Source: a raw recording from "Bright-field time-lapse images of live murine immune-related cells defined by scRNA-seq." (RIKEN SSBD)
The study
The depositors filmed single live mouse cells without labels, then isolated each with an automated cell picker and profiled it by single-cell RNA sequencing, which gave its type. One set covers three cell lines (T cell, leukemia, hematopoietic progenitor); the other covers primary blood CD4+ T, CD8+ T and B cells.

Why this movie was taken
It is one of many recordings in a collection pairing images of individual cells with sequencing-defined types; it was not chosen for any event. This cell was assigned to the T cell line; the lines were apparently imaged as a mixture (inferred from the file name). No treatment or stimulus is recorded; medium, temperature and substrate are unknown. Greyscale transmitted light, 20x objective, one focal plane: brightness is optical contrast and depends on focus, not a reporter. 30 frames, 1 min apart, 0 to 29 min. The field is 32 x 32 µm, enlarged 4x (bicubic) to 0.08 µm per pixel, so the enlargement adds no real detail; contrast is fixed and no frames were dropped or averaged. The crop appears re-centred on the cell in each frame (inferred), so travel across the dish cannot be read.

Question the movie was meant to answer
What do the outline, size and internal texture of this single cell look like over 29 min, and do they change?

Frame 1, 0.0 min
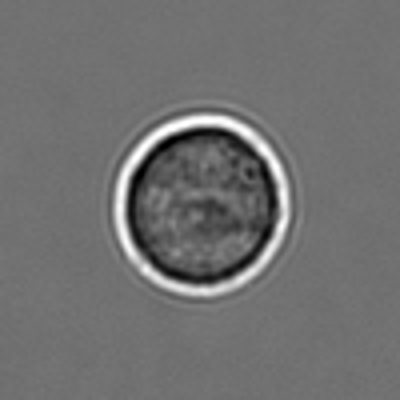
This single mouse lymphoid cell, assigned to a T cell line by its RNA, is resting as a near-sphere, with no visible lamellipodium, uropod, bleb or cleavage furrow. Cortical actomyosin tension and the pressure of the cytoplasm normally hold an unattached lymphocyte round. A polarising T cell instead builds an actin-rich front and a contractile rear. The smooth, unbroken outline therefore suggests weak adhesion and no strong polarity, although one focal plane cannot show the contact with the dish.

The cell is about 12 to 14 µm across, the uncertainty coming from the refractive halo at its edge. That is larger than a resting blood T cell, typically 6 to 8 µm, and fits a growing, cycling line. In such cells a large nucleus usually fills most of the volume, leaving a thin rim of cytoplasm with mitochondria and vesicles. Here the mottled interior shows no clear nuclear boundary; the darker central patch could be chromatin, nucleoli or overlying organelles. A small ringed granule near the periphery is probably a vesicle or lipid droplet. The intact edge and even texture give no sign of lysis or apoptotic fragmentation.

With no recorded stimulus, the recording asks how stable this shape, size and internal organisation are over 29 minutes.

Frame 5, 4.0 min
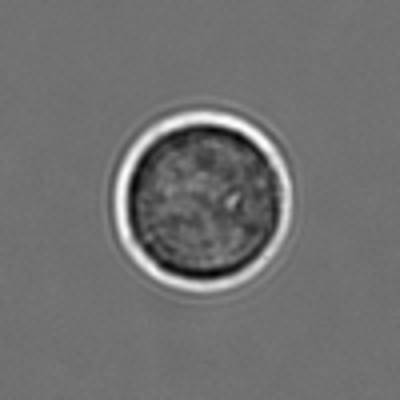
The cell keeps its round shape and size while its contents shift from minute to minute. With the outline steady, cortical tension still appears evenly balanced, with no sign of polarisation or spreading.

Inside, the peripheral ringed granule is lost from view by 2 min. A refractile granule appears on the opposite side at 1 min and moves outward by just under 1 µm per minute, dimming by 3 min as a brighter one appears across the cell. That second one then shifts about 1 µm inward. These are probably vesicles or lipid droplets carried by motors or jostled in the cytoplasm, though one-minute gaps make their identities uncertain.

The central dark patch sharpens, resolves into several patches by 3 min, then becomes diffuse. They could be nucleoli or dense chromatin, but this is not evidence of chromosome condensation. Part of the mottling carries over each minute, turned by no more than about 10°, so a slight roll or focus drift fits better than a wholesale rearrangement of organelles.

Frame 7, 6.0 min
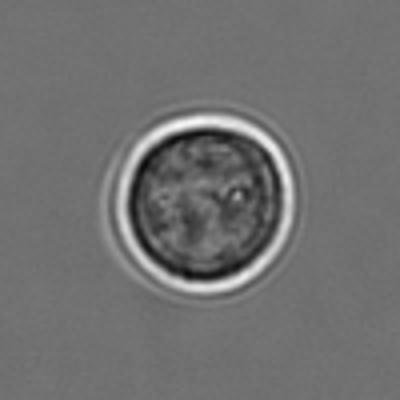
The cell keeps its size, about 14 µm across the halo, but its outline becomes slightly less circular by 6 min: one upper shoulder stands about 0.3 µm proud while the top and the other shoulder look faintly flat. Small, uneven changes in cortical actomyosin tension could do this. The rim is also doubled, with a faint second outline displaced by about 1.3 µm outside one flank and inside the opposite one. The weakly held cell therefore probably jumped while the image was being taken, which makes the shape change less certain. One frame is not enough to call it polarisation, and no protrusion or bleb is visible.

One refractile granule, probably the one that had shifted inward by 4 min, remains in view. It drifts about 0.3 µm toward the cell centre, then roughly 0.7 µm back outward and sideways. That reversal suggests a vesicle or lipid droplet jostled or briefly moved by motors rather than transported steadily. Its persistence also argues against large rolling over these two minutes, although smaller rotation remains possible.

The surrounding texture still changes. A pale, curved border around the centre at 5 min might be part of the nuclear edge, but it is lost by 6 min.

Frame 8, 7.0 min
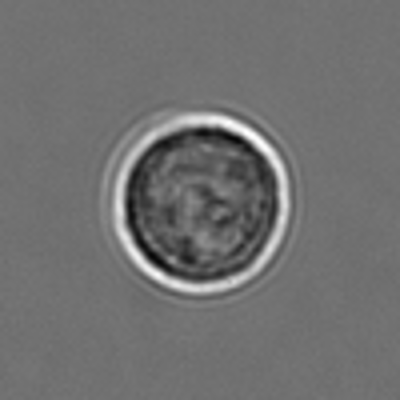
The cell stays round and nearly constant in size, about 14 µm across the halo, while its interior shifts again. The raised shoulder of 6 min has gone without becoming a front or rear, so a small difference in cortical tension, or the cell moving during the exposure, still explains it better than polarisation.

The refractile granule dims, and a ringed spot closer to the centre is probably the same vesicle or lipid droplet, displaced by about 1.5 µm. That is a larger step than before, and motor transport could easily cover it in a minute. The rest of the texture gives no clear shared turn over this minute, so rolling in the image plane is not supported, although a weakly held sphere tipping out of that plane would carry the granule and replace the mottling together.

Pale arcs just inside the edge lie opposite a faint outer arc, as a second, displaced outline of the same cell would. They probably record the cell shifting by about 1 µm during the exposure and do not mark a nuclear border.

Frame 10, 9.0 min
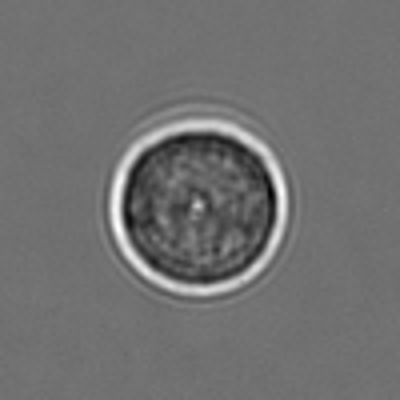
The cell stays spherical and about 14 µm across the halo, so its cortex still holds the contents under nearly even tension while the interior changes. A slight irregularity marks one upper shoulder at 8 min, and the top looks faintly flattened at 9 min. These shallow departures come and go without building a front, rear or bleb, which fits small cortical fluctuations. At 9 min the rim is doubled again by about 1 µm, so the loosely held cell probably shifted during that exposure too.

Inside, a ringed bright spot lies nearly 3 µm across the cell at 8 min, beyond the centre, then about 1 µm back, almost central and brighter, at 9 min. If it is the same vesicle or lipid droplet, it has reversed again, as expected of jostling or bidirectional motor transport. A dark peripheral patch may shift in a similar direction by 8 min, keeping slight rolling possible. Because a spherical cell acts as a lens, the central spot at 9 min could instead be focused light, so I would not call it granule growth or centring.

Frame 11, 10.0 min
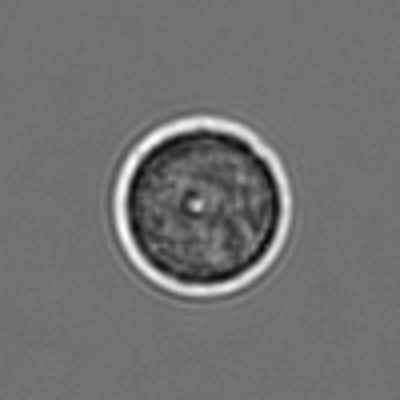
The cortex now departs locally from a smooth sphere: a shallow notch, only a few tenths of a micrometre deep, marks one upper shoulder. A patch of actomyosin may be pulling in there, or the membrane may be folding beside a very low bulge. Blebs often begin where cortex weakens or detaches, but no distinct bleb is visible. The notch has no matching indentation opposite, so it does not suggest a cleavage furrow. The rest of the cell stays round at about 14 µm across the halo, without a front or rear.

The bright central spot persists and is more compact, now about half a micrometre off centre with a dark crescent on one side. That slightly favours a real vesicle or lipid droplet over light focused by the cell itself, though a focus shift could contribute. The surrounding texture still matches that of 9 min once it is turned anticlockwise by about 13°, from near the centre out to the rim, so the weakly held cell has probably rotated slightly as a whole.

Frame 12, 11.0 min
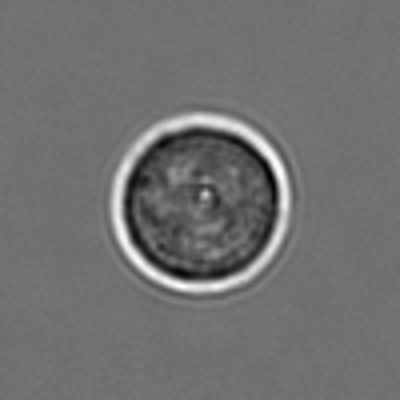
The cortex has smoothed out again: the shallow notch on one upper shoulder is gone within a minute, leaving no bulge, fold or furrow, and the cell is still about 14 µm across the halo. Cortical actin and myosin turn over within tens of seconds in other cells, so a brief local contraction or small membrane fold could relax this fast. The dent could equally have rolled out of the focal plane. The other upper shoulder now looks faintly flattened, which fits either a roaming cortical fluctuation or a turned cell, and still gives no front or rear.

The bright spot shifts about 1 µm, passing to the other side of the centre, and its dark crescent has switched sides too. Because it has stayed within about 1 µm of the centre since 9 min while the surrounding texture changed, light focused by the tilting cell now seems at least as likely as a vesicle or lipid droplet, weakening my preference at 10 min.

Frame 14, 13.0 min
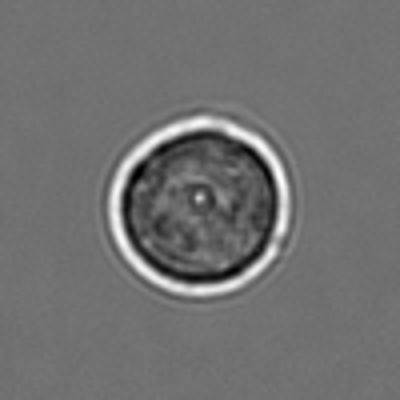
The cortex is disturbed again, and in more than one place. The cell is smooth and nearly circular at 12 min. By 13 min one upper shoulder has flattened by about a quarter of a micrometre, a small step marks the other beside a very low peak, and a narrow nick interrupts the edge on the lower flank below it. Patches of actomyosin contraction beside softer cortex, or small membrane folds, could produce this within a minute. A tiny surface particle could also cause the nick. The step and nick lie about a quarter-turn apart, not opposite, so they do not outline a cleavage furrow. With no distinct bleb and size still near 14 µm across the halo, they remain weak fluctuations or relief rolled into view.

The bright spot is broader and dimmer at 12 min, then compact again, staying under 1 µm from the centre. Much of the surrounding mottling carries over from 11 to 13 min, rocking by only about 6° one way and back, while the spot shifts by over half a micrometre. Focused light remains possible so near the centre, but a vesicle or lipid droplet moving a little against its surroundings is at least as likely.

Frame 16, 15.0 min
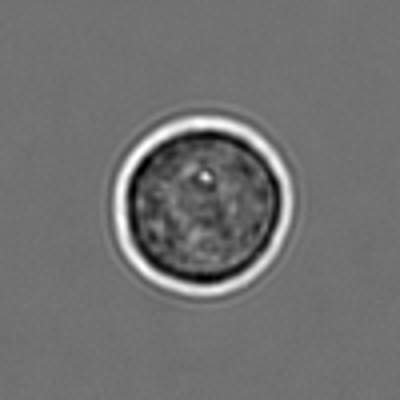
The cell's cortex returns to an even, nearly spherical shape: the step and nick of 13 min are gone by 14 min, while its size stays near 14 µm across the halo. The faint flattening of a shoulder at 15 min is no larger than earlier flicker. Brief contractions relaxing, small membrane folds flattening, a surface particle leaving or the cell turning could each erase such marks. None led to a bleb, furrow or polarised front.

The bright spot moves about 1.5 µm outward by 14 min, then holds more than 2 µm from the cell centre at 15 min, still compact and dark-rimmed. Light focused by a round cell should stay nearer its centre, so a refractile vesicle or lipid droplet is now the more likely reading. A quick motor-driven step, or a roll out of the image plane, could have carried it. Within the plane the contents turn clockwise by only about 8° in each of these two minutes, too little to move a body so near the centre that far.

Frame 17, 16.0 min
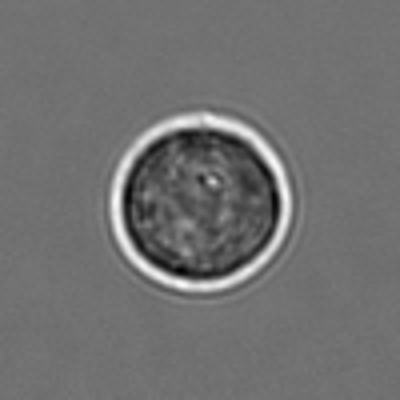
The weakly held cell has probably turned by some 15 to 25° within its imaged plane. The bright granule shifts about 1 µm sideways and slightly inward. Dark patches on both flanks and a pale patch opposite the granule appear displaced in the same rotational sense. A turning sphere explains this shared motion more simply than a motor pulling one vesicle. However, swirling cytoplasm could look similar, and the patch matches are tentative because the texture also changes. The granule remains nearly 2 µm from the cell centre, still favouring a refractile vesicle or lipid droplet over light focused by the cell, although its dark rim has become a spot on one side.

A narrow nick and tiny step now interrupt the top edge, and one upper shoulder is flatter. A small membrane fold, local actomyosin contraction or surface particle could produce the nick, and turning may have brought it into view. Size stays near 14 µm across the halo, with no bleb, polarised front or opposing furrow.

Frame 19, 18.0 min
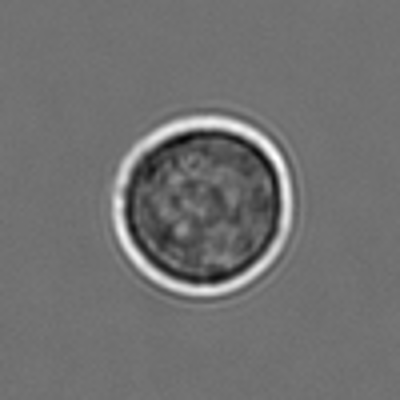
The weakly held cell has probably reversed its turn. The granule and the texture, which had swung clockwise by 16 min, swing back anticlockwise by roughly 15° by 17 min and by a further 25° or so by 18 min. The first step is tentative, but in the second the texture shifts by the same angle from near the centre out to the rim. A near-rigid turn explains that better than circulating cytoplasm, and the change of direction suggests passive rocking rather than a steadily driven rotation.

The refractile vesicle or lipid droplet moves about 1 µm outward and dims at 17 min, then is lost as a bright spot. A faint ringed spot farther out at 18 min, where the turn would carry it, may be the same body out of focus, so its fading need not mean fusion or breakdown.

The cortex stays nearly spherical at about 14 µm, but its shallow irregularities appear at the top at 16 min, on one flank at 17 min and on the other at 18 min. They do not follow the turning contents, which favours brief contractions, folds or an imaging effect over one attached particle. No bleb or polarised front develops.

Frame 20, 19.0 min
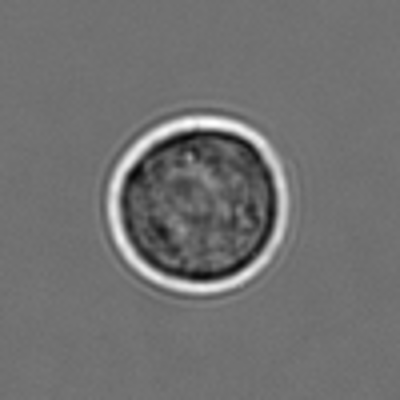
The round cell has nearly stopped turning, and the vesicle or lipid droplet has come back into sharp view. The ringed spot, displaced outward by only about half a micrometre, is again a compact bright granule with a dark side, now about 4 µm from the cell centre. This supports the 18 min reading that it went out of focus rather than fusing or breaking down. The outer texture swings back clockwise by no more than about 10°, while the granule and inner texture hardly turn, so a rigid turn explains this minute less well than small local motion or tilt.

The cortex is now flat by about 0.2 µm over one upper shoulder, as it was at 18 min, and stands out by a similar amount on the other, making a low, rounded corner. Uneven cortical tension lasting more than a minute could hold that shape. A narrow nick returns at the top, roughly where one lay at 16 min despite the turn between. A mark that keeps its place while the contents turn is not carried with them, so coarse image sampling is as likely there as a fold. Size holds near 14 µm, without a bleb, furrow or polarised front.

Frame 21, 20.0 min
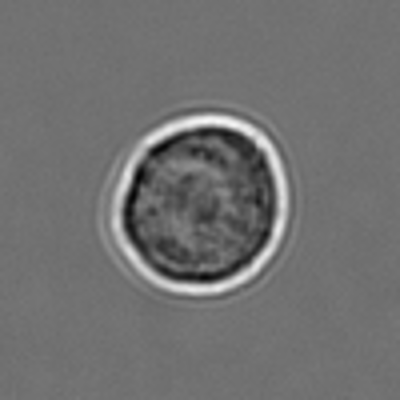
The cortex now departs from a sphere more clearly than at any earlier point. One upper shoulder flattens into a nearly straight edge that dips inward by more than 0.3 µm toward the flank. The other, already a low corner at 18 and 19 min, bulges outward by about 0.4 µm and carries a notch on its far side. The cell is now about 13.0 µm long toward the bulge and 11.8 µm at its narrowest, inside the halo. Uneven actomyosin tension could draw one patch inward while the cytoplasm pushes out the softer stretch beside it. Folds or tilt could add to this, but a focus shift alone should not make such a lopsided outline. The indentations are not paired across the middle, and overall size holds, so this is neither a furrow nor obvious volume loss. The bulge is too low and broad for a distinct bleb, and no polarised front has formed. A fine nick at the lower edge lies close to a small mark seen there since 2 to 3 min while the contents turned, so it need not belong to the cortex.

The vesicle or lipid droplet has lost its bright core. A faint spot among dark granules about 1 µm sideways may be it. The texture shows no strong shared turn, which fits local movement or deformation.

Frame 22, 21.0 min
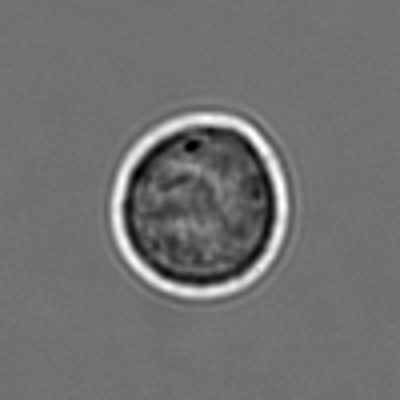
The cortex has only partly recovered its even tension. The shoulder that dipped inward at 20 min is rounded again, but the low bulge on the other persists, still about 0.4 µm proud, and the edge below it is nearly straight. The cell is therefore still drawn out toward that shoulder, about 13.1 µm against 12.1 µm across, inside the halo. The bulge has built up over about three minutes and crept some 30° round the edge since 18 min, without a matching turn of the contents. Local actomyosin relaxing on one side while the cytoplasm presses out a softer stretch on the other could do this. The fine mark at the lower edge stays almost in place and is probably not cortical. Overall size holds, without a distinct bleb, furrow or polarised front.

A compact, very dark granule, about 1 µm across, now lies just inside the top edge, within 1 to 2 µm of the dark granules there at 20 min. It is probably the earlier vesicle or lipid droplet, since a refractile body can switch from bright to dark as it moves through focus. A different organelle coming into view is possible; darkness alone does not show condensed chromatin. The rest of the texture turns by no more than about 5°, so renewed rolling is not established.

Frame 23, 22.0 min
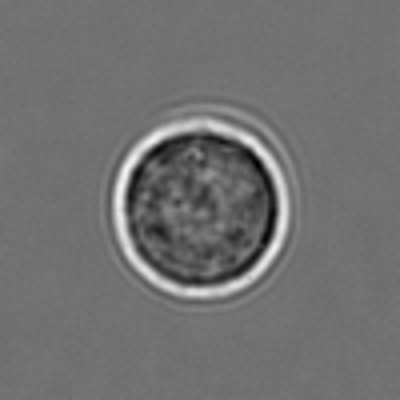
The cell's cortical tension has evened out again: the low bulge and the straight edge beside it are gone within this minute, and the outline is close to circular, leaving only a low peak and step at the top. Size stays near 14 µm across the halo, without a bleb, furrow or polarised front, so a deformation that took about three minutes to build has collapsed in one. A faint second outline, offset by about 1.4 µm, doubles the rim above the cell. The weakly held cell therefore probably moved during the exposure, but that cannot account for a bulge seen in the frames before.

The very dark granule has given way to a small bright arc with dark spots under 1 µm farther inward. It is probably the same vesicle or lipid droplet passing through focus, so its fading need not mean fusion or breakdown.

The mottling has changed too much to show a shared turn, and its inner and outer parts do not agree on one, so rolling cannot be judged here.

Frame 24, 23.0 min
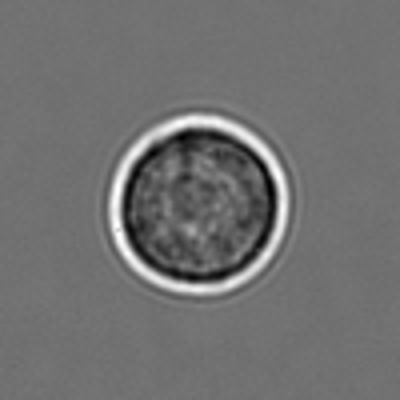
The cell keeps its nearly spherical form, about 14 µm across the halo, with its cortex still close to even tension. The step at the top has smoothed, while one upper shoulder is slightly flatter, another small shift of the kind seen throughout. No bleb, furrow or polarised front develops.

The vesicle or lipid droplet is no longer distinct: a dark streak now reaches inward from the top edge within about 1 µm of its last position, probably the same body blurred or neighbouring organelles coming into view. The central texture roughly keeps its orientation, while the outer patches have no single good match, so no roll is established. The doubled rim of 22 min is gone, as expected if the cell was still during this exposure.

Pale arcs partly enclose a smoother central area about 5 µm wide. It might be part of the nucleus, but similar arcs have vanished before.

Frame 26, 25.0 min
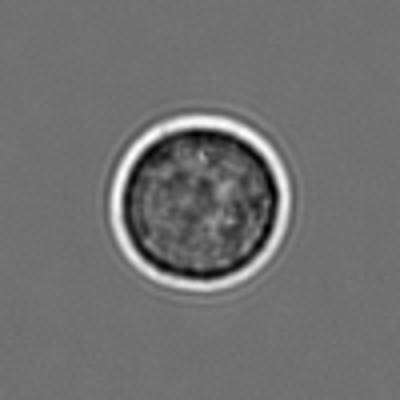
The cortex keeps the cell nearly spherical, about 14 µm across the halo, and its irregularities are still brief. Faint ripples mark one upper flank at 24 min; by 25 min these have smoothed and a tiny step sits on one shoulder. No bleb, furrow or polarised front forms.

The weakly held cell has probably rocked again. By 24 min its texture matches that of 23 min once turned anticlockwise by some 20 to 25°, in the central and outer parts alike, and by 25 min it seems to have swung partly or wholly back. The return is tentative because its match is weak.

A compact granule with a bright spot and dark bars reappears near the top by 24 min, then shifts only about half a micrometre and remains bright at 25 min, about 4 µm from the centre. It is probably the vesicle or lipid droplet lost from focus at 23 min, though another could have taken its place, and a turn may have brought it into view.

The smoother central area is lost by 24 min as new patches and arcs appear, weakening its reading as nucleus.

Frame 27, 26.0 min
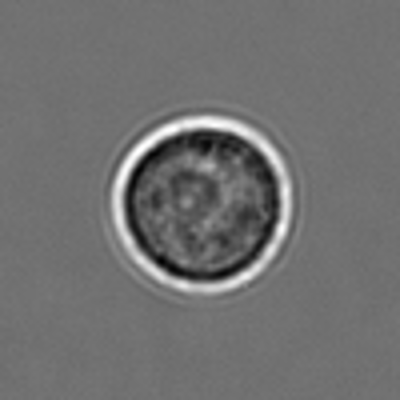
The cell's cortex still holds it nearly spherical, about 14 µm across the halo. The tiny step on one shoulder has softened into a slight flattening, and a faint irregularity touches the lower edge. These are no larger than earlier flicker, and no bleb, furrow or polarised front forms.

Near the top, the granule's compact bright spot is replaced by a dark body just under 1 µm outward and a diffuse pale patch about as far inward. The same vesicle or lipid droplet passing through focus could produce this, as could a neighbouring organelle coming into view.

Near the centre, two dark patches persist but now join into an arc, nearly 4 µm wide, around a pale spot that has brightened. The texture as a whole, from centre to rim, matches the previous minute best after a clockwise turn of about 10°, so the cell has probably rolled slightly with its contents. The arc might be nuclear or nucleolar structure, but one minute's continuity cannot establish that.

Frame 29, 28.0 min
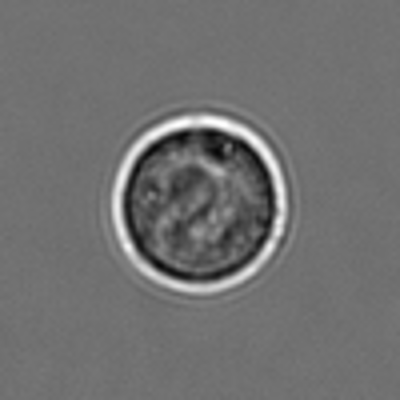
The weakly held cell has probably kept rolling slightly in the same clockwise sense, by up to about 10° by 27 min and a further 5 to 10° by 28 min. The granule near the top travels along the inside of the cortex, becoming a pair of dark bars by 27 min. By 28 min it is a dark body with a bright spot beside it, so it is probably the same vesicle or lipid droplet refocusing. A pale arc just inward turns the same way, mostly in the last minute, when a granule on one flank joins in. Because the outer texture turned less than the centre by 27 min, circulating cytoplasm or separate organelle movement remains possible.

The central dark area and its pale upper border persist through 28 min. That makes a nuclear or nucleolar edge slightly more plausible, but not established.

The cortex stays near-circular at both times. Faint ripples mark one flank at 28 min, but the cell's width changes by only about 0.2 µm, within its usual flicker, so no contraction of the whole flank is shown. No furrow or front forms.

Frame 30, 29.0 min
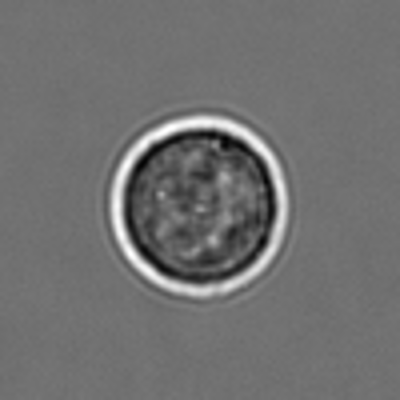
The cell ends the recording as it began, nearly spherical and about 14 µm across the halo, with its cortex again under fairly even tension. The faint flank ripples of 28 min have smoothed without any measurable change in width. Slight shoulder flattening and a tiny nick at the lower edge match earlier flicker.

The granule near the top stays within about 1 µm, but its bright and dark sides have swapped, as expected of a vesicle or lipid droplet moving through focus. The flank granule shifts about 0.7 µm inward without clearly turning, so continued rolling is not supported. The central dark area breaks into small patches and its pale border is lost, weakening the nuclear-edge reading of 28 min.

Over 29 minutes, size and overall form held while internal texture and small cortical irregularities kept changing, with no sign of division, sustained polarisation or lysis.

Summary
This cell from a mouse T cell line behaves as a weakly attached sphere. Its cortex, normally a tensioned actomyosin layer, holds the cytoplasm in, and no side becomes a lasting front or rear. It stayed near 14 µm across the halo from 0 to 29 min, and 12.3 to 12.6 µm inside it.

The cortex was not perfectly still. Most departures, such as the notch at 10 min and the flat shoulder at 13 min, were 0.3 µm or less and gone within a minute. One was larger: a low bulge on an upper shoulder grew from 18 to 21 min, reaching about 0.4 µm beside a shoulder that flattened, and vanished by 22 min.

Inside, the mottling changed every minute but often carried over after a small turn. The contents turned clockwise from 13 to 16 min, swung back anticlockwise by 18 min, and rocked again from 23 min. A refractile granule, probably a vesicle or lipid droplet, moved and passed in and out of focus, though its identity across gaps is uncertain. No division, sustained polarisation, distinct bleb or lysis was seen.

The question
The movie answers this partly. Outline and size are clear: the edge usually strays from a circle by about 0.07 µm (root mean square), rising to about 0.19 µm at 20 min, and the cross-section varies by under 4%. For comparison, another cell of this T cell line on the same plate strays by about 0.33 µm and forms lobes. One plane cannot give volume or rule out flattening against the dish.

Internal texture certainly changes: the diffuse dark centre at 0 min, bright central spot at 10 min and scattered patches at 18, 22 and 29 min differ plainly. Rocking explains part of it; organelle movement and focus are mixed into the rest. No nuclear boundary could be established.

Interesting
1. The bulge of 18 to 21 min crept about 30° round the edge without a matching turn of the contents, then collapsed within a minute. A local loss of cortical tension, or a slow contraction moving round the cortex, could do this. Blebs usually expand in 10 to 30 s and retract over 1 to 2 min (PMC4632591), so this was slower to build and lower than a typical bleb. Confidence in the shape change is high for 20 and 21 min and moderate before; confidence in the cause is low. Labelled actin and myosin imaged every few seconds, with and without a myosin inhibitor, would test it. Finer nicks at the top and lower edge recur in the same places whatever the turn, and may be imaging marks.

2. The contents rocked by up to about 25° per minute and reversed. At 6, 7, 9 and 22 min the rim was also doubled by 1.1 to 1.4 µm, as if the cell moved during the exposure; two other cells on the plate showed no such doubling then. Both fit a sphere barely held by the dish and jostled passively, though circulating cytoplasm is not excluded. Confidence is moderate. Surface beads with a nuclear dye would separate the two.

3. This cell is rounder and slightly larger than its plate neighbour of the same line, and shows no nuclear edge. It might be late in the cell cycle, since cells entering mitosis round up and swell by 10 to 30% (PMC7423972), or it might simply be less attached. Confidence is low: no chromosome figure or division appears. A DNA dye or a longer recording would decide.

4. The refractile granule reversed direction and switched between bright and dark. Between 15 and 18 min it turned with the contents, but its outward step at 14 min did not come from an in-plane turn. Confidence is moderate that a refractile body exists, and low that it is always the same one. Lipid and lysosome dyes with fast focal stacks would test this.

